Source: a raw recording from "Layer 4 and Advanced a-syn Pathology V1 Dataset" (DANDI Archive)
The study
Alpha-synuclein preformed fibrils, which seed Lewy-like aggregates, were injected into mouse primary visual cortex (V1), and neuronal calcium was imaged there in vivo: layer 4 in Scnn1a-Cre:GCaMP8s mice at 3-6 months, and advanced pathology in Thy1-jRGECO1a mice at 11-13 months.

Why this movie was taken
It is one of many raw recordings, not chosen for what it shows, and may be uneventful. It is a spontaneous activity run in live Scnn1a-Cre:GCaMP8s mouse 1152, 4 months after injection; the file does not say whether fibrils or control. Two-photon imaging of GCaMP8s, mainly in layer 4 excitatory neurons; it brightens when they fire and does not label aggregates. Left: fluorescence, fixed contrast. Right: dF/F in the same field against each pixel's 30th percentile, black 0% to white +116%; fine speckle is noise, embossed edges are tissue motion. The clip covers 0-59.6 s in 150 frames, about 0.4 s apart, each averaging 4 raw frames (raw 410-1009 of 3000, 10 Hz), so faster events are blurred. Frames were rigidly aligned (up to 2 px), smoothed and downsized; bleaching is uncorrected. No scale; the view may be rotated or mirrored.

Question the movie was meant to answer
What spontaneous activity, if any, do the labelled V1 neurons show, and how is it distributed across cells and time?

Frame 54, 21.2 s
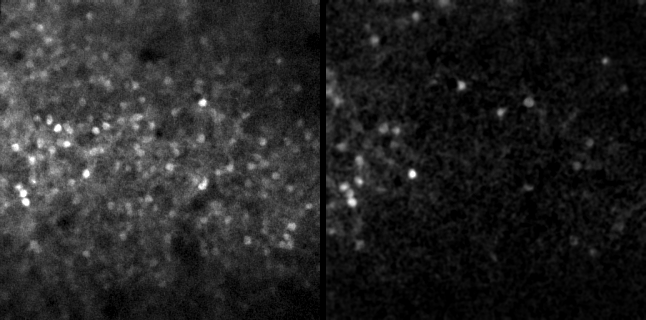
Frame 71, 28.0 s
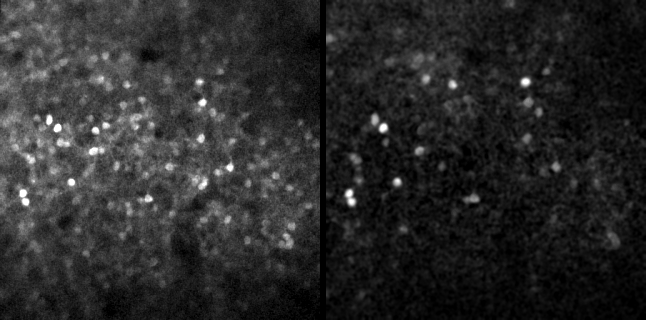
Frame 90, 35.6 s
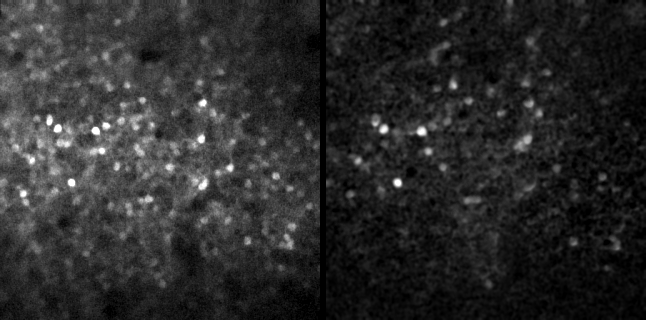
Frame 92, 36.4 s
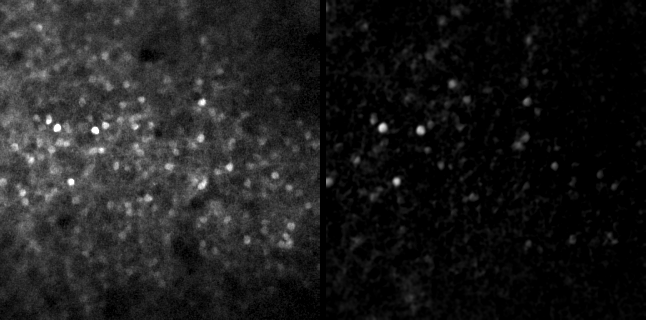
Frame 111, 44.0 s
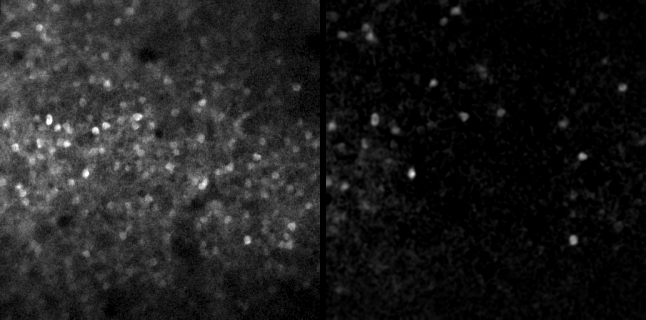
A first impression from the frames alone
Two neighbouring neurons take turns for tens of seconds. Seen: one soma is active at the start and again at 23.6-38.8 s. Its close neighbour is the strongest soma at 20.4-22.0 s and again from about 40 s to the end. They exchange at about 23 s (at 23.6 s both are visible, the first bright and the second faint) and again across the lull near 38-40 s. Their distinct positions rule out one cell being displaced sideways. Inference: the swap could reflect competition through shared inhibition or membership of opposing ensembles, or two somata at slightly different depths entering focus in turn. Their repeated exchange makes them a compact test of the larger alternation.

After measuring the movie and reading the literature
Neighbouring neurons' turn-taking mirrors a field-wide switch
In one minute of recording, two neighbouring nerve cells in a mouse's visual cortex took turns being active for many seconds, and this is largely accounted for by two intermingled groups of cells switching across the whole field, although a weak link between the two cells cannot be ruled out.

Two neighbouring labelled somata, A and B, alternate over tens of seconds in one 60 s clip. They are 17 px apart with fixed centroids. Their neuropil-subtracted traces correlate at -0.73, and both exceed 0.5 dF/F in only 2 of 150 frames. One correction: the first hand-over is not an exchange, because both are low from 12.4 to 19.6 s, with B starting to rise at about 17 s.

First, what could not be tested. There is no z-stack, eye or running record; the rest of the session was not available; and the test for a private link between the cells is weak. An injected antagonism of up to 0.4 SD falls within the null range, so only a strong link is excluded.

Opposing-group membership is supported; local competition gains no support. The first component, 35% of the variance of 104 cells, separates cells active at 0-12 and 22-37 s from cells active around 17-22 s and after 40 s. Computed without A and B it brings their correlation to +0.04, and computed from 79 cells over 60 px away, to +0.01. Opposition does not depend significantly on distance, and opposite-group neighbours are as common as under shuffled labels (17 against 20.4). The switches are not clean swaps: at the largest, 43 of 104 cells fell and 4 rose.

Against this reading, the pair is extreme: it is the most negative of 103 near pairs, and A is B's most opposed partner. A also outlasts its group by about 4 s at the second switch, and B's onsets are about 2 s off its group's median.

Other movies: a field-wide step above null in 5 of 5 (one marginal), alternation with a return in 3 of 5, a close complementary pair in 0 of 5.

Focus change stays open at 10-15%. Structure away from detected somata differs repeatably between states, one vessel shadow moves with them (0.56), and resting blobs both dim and brighten. Against it, A's off-state soma is sharp and similar in B's state and the lull, and cells change at different times.

Averaging into 0.4 s frames cannot make blocks of many seconds, and rigid alignment leaves 0.15 px. The excerpt can mislead: one minute of a five-minute run holds three hand-overs, so the alternation may not persist.

The driver of the groups (gaze, behavioural state, internal dynamics) is untested. Alpha-synuclein cannot be invoked, since the injection is not stated. Nearest opened paper: PMC8376248, spontaneous V1 ensembles. This is a new instance of a known kind.

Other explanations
(1) Local competition through shared inhibition, about 10-15%. For: closest strongly opposed pair, strong mutual rank, B's second onset overlaps A's decay; low power means a weak link survives. Against: partial r about 0; opposition does not depend significantly on distance (p = 0.20, 0.14); strong opposition (r < -0.5) is 4.9% of near pairs against 5.1% beyond 200 px; A falls silent several seconds before B starts the first time. (2) Focus shift swapping depths, 10-15%, not excluded. For: structure away from detected somata differs repeatably between A and B states (r = 0.43, control -0.03), and its PC1 tracks A-B at -0.83, -0.69 with time removed; one vessel shadow's y position correlates 0.56 with A-B; resting blobs dim as often as they brighten (A1-Q1: 20% up, 16% down; B2a-Q2: 11% up, 25% down). Against: that PC1 follows the A-group activity and may be defocused light; A when off stays a sharp soma of similar net brightness in B's state and in the lull (about 207 vs 229 above surround), B's resting level likewise; cells change at different times; low-activity blobs keep mean contrast 0.24-0.26 in all epochs, but this is a mean over blobs selected for low variance, and the simulated blur that lowers half of all blobs is not a true depth shift. (3) One cell displaced sideways: under 1% (fixed centroids, residual shift sd 0.15 px). (4) Neuropil or bleaching: under 3%; subtraction strengthens the effect and it reverses. (5) Selection of one pair among many with slow traces: compatible; near pairs at r < -0.5 are 5 against 3.5 expected.

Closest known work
Nearest: PMC8376248 (opened, passages), ensembles in spontaneous activity of awake mouse visual cortex. Same: coactive groups in spontaneous activity. Differs: L2/3, coactivity within single frames, and the passages read do not describe neighbours held in opposite states for 10-20 s. Left as new: only that description in labelled, mainly layer 4 cells, in one clip. PMC8643497 (opened, passages): L2/3 somatosensory cortex 9 months after striatal fibrils; pair correlations unchanged when stationary, raised during whisking. PMC10506534 (opened, passages): saccade-responsive cells in head-fixed mice including Scnn1a; bears on the gaze rival but concerns time-locked responses. PMC7728401 (opened, passages): non-negative latent factors in spontaneous activity, including mouse visual cortex. PMC7318612 (opened, passages): z-motion in V1 two-photon imaging creates false correlations, in synapses rather than somata.

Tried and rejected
Strong pair-specific antagonism: not found, weak antagonism not testable. Benchmark: of 84 pairs with r < -0.6, removing PC1 leaves a median partial r of -0.02 (5th-95th percentile -0.48 to 0.30), so this pair is typical. Spatial clustering of opposite groups: 17 close pairs against 20.4 (13-28) shuffled. Sideways displacement. Vessel shadows as focus proxy: mixed, one at 0.56, inconclusive. Resting-blob contrast as focus test: does not decide. Motion score at state changes in the main movie: 1.8, 0.3, 2.4, 0.5 at 4.8, 12.4, 22.0, 36.4 s against a 90th percentile of 1.8, so motion accompanies the 22 s switch but not those at 12.4 and 36.4 s; in other3 and other4 some switches also have raised scores (2.0-2.5). Alignment shifts from frame borders: nothing to read. Cross-session field match: failed, weak control.

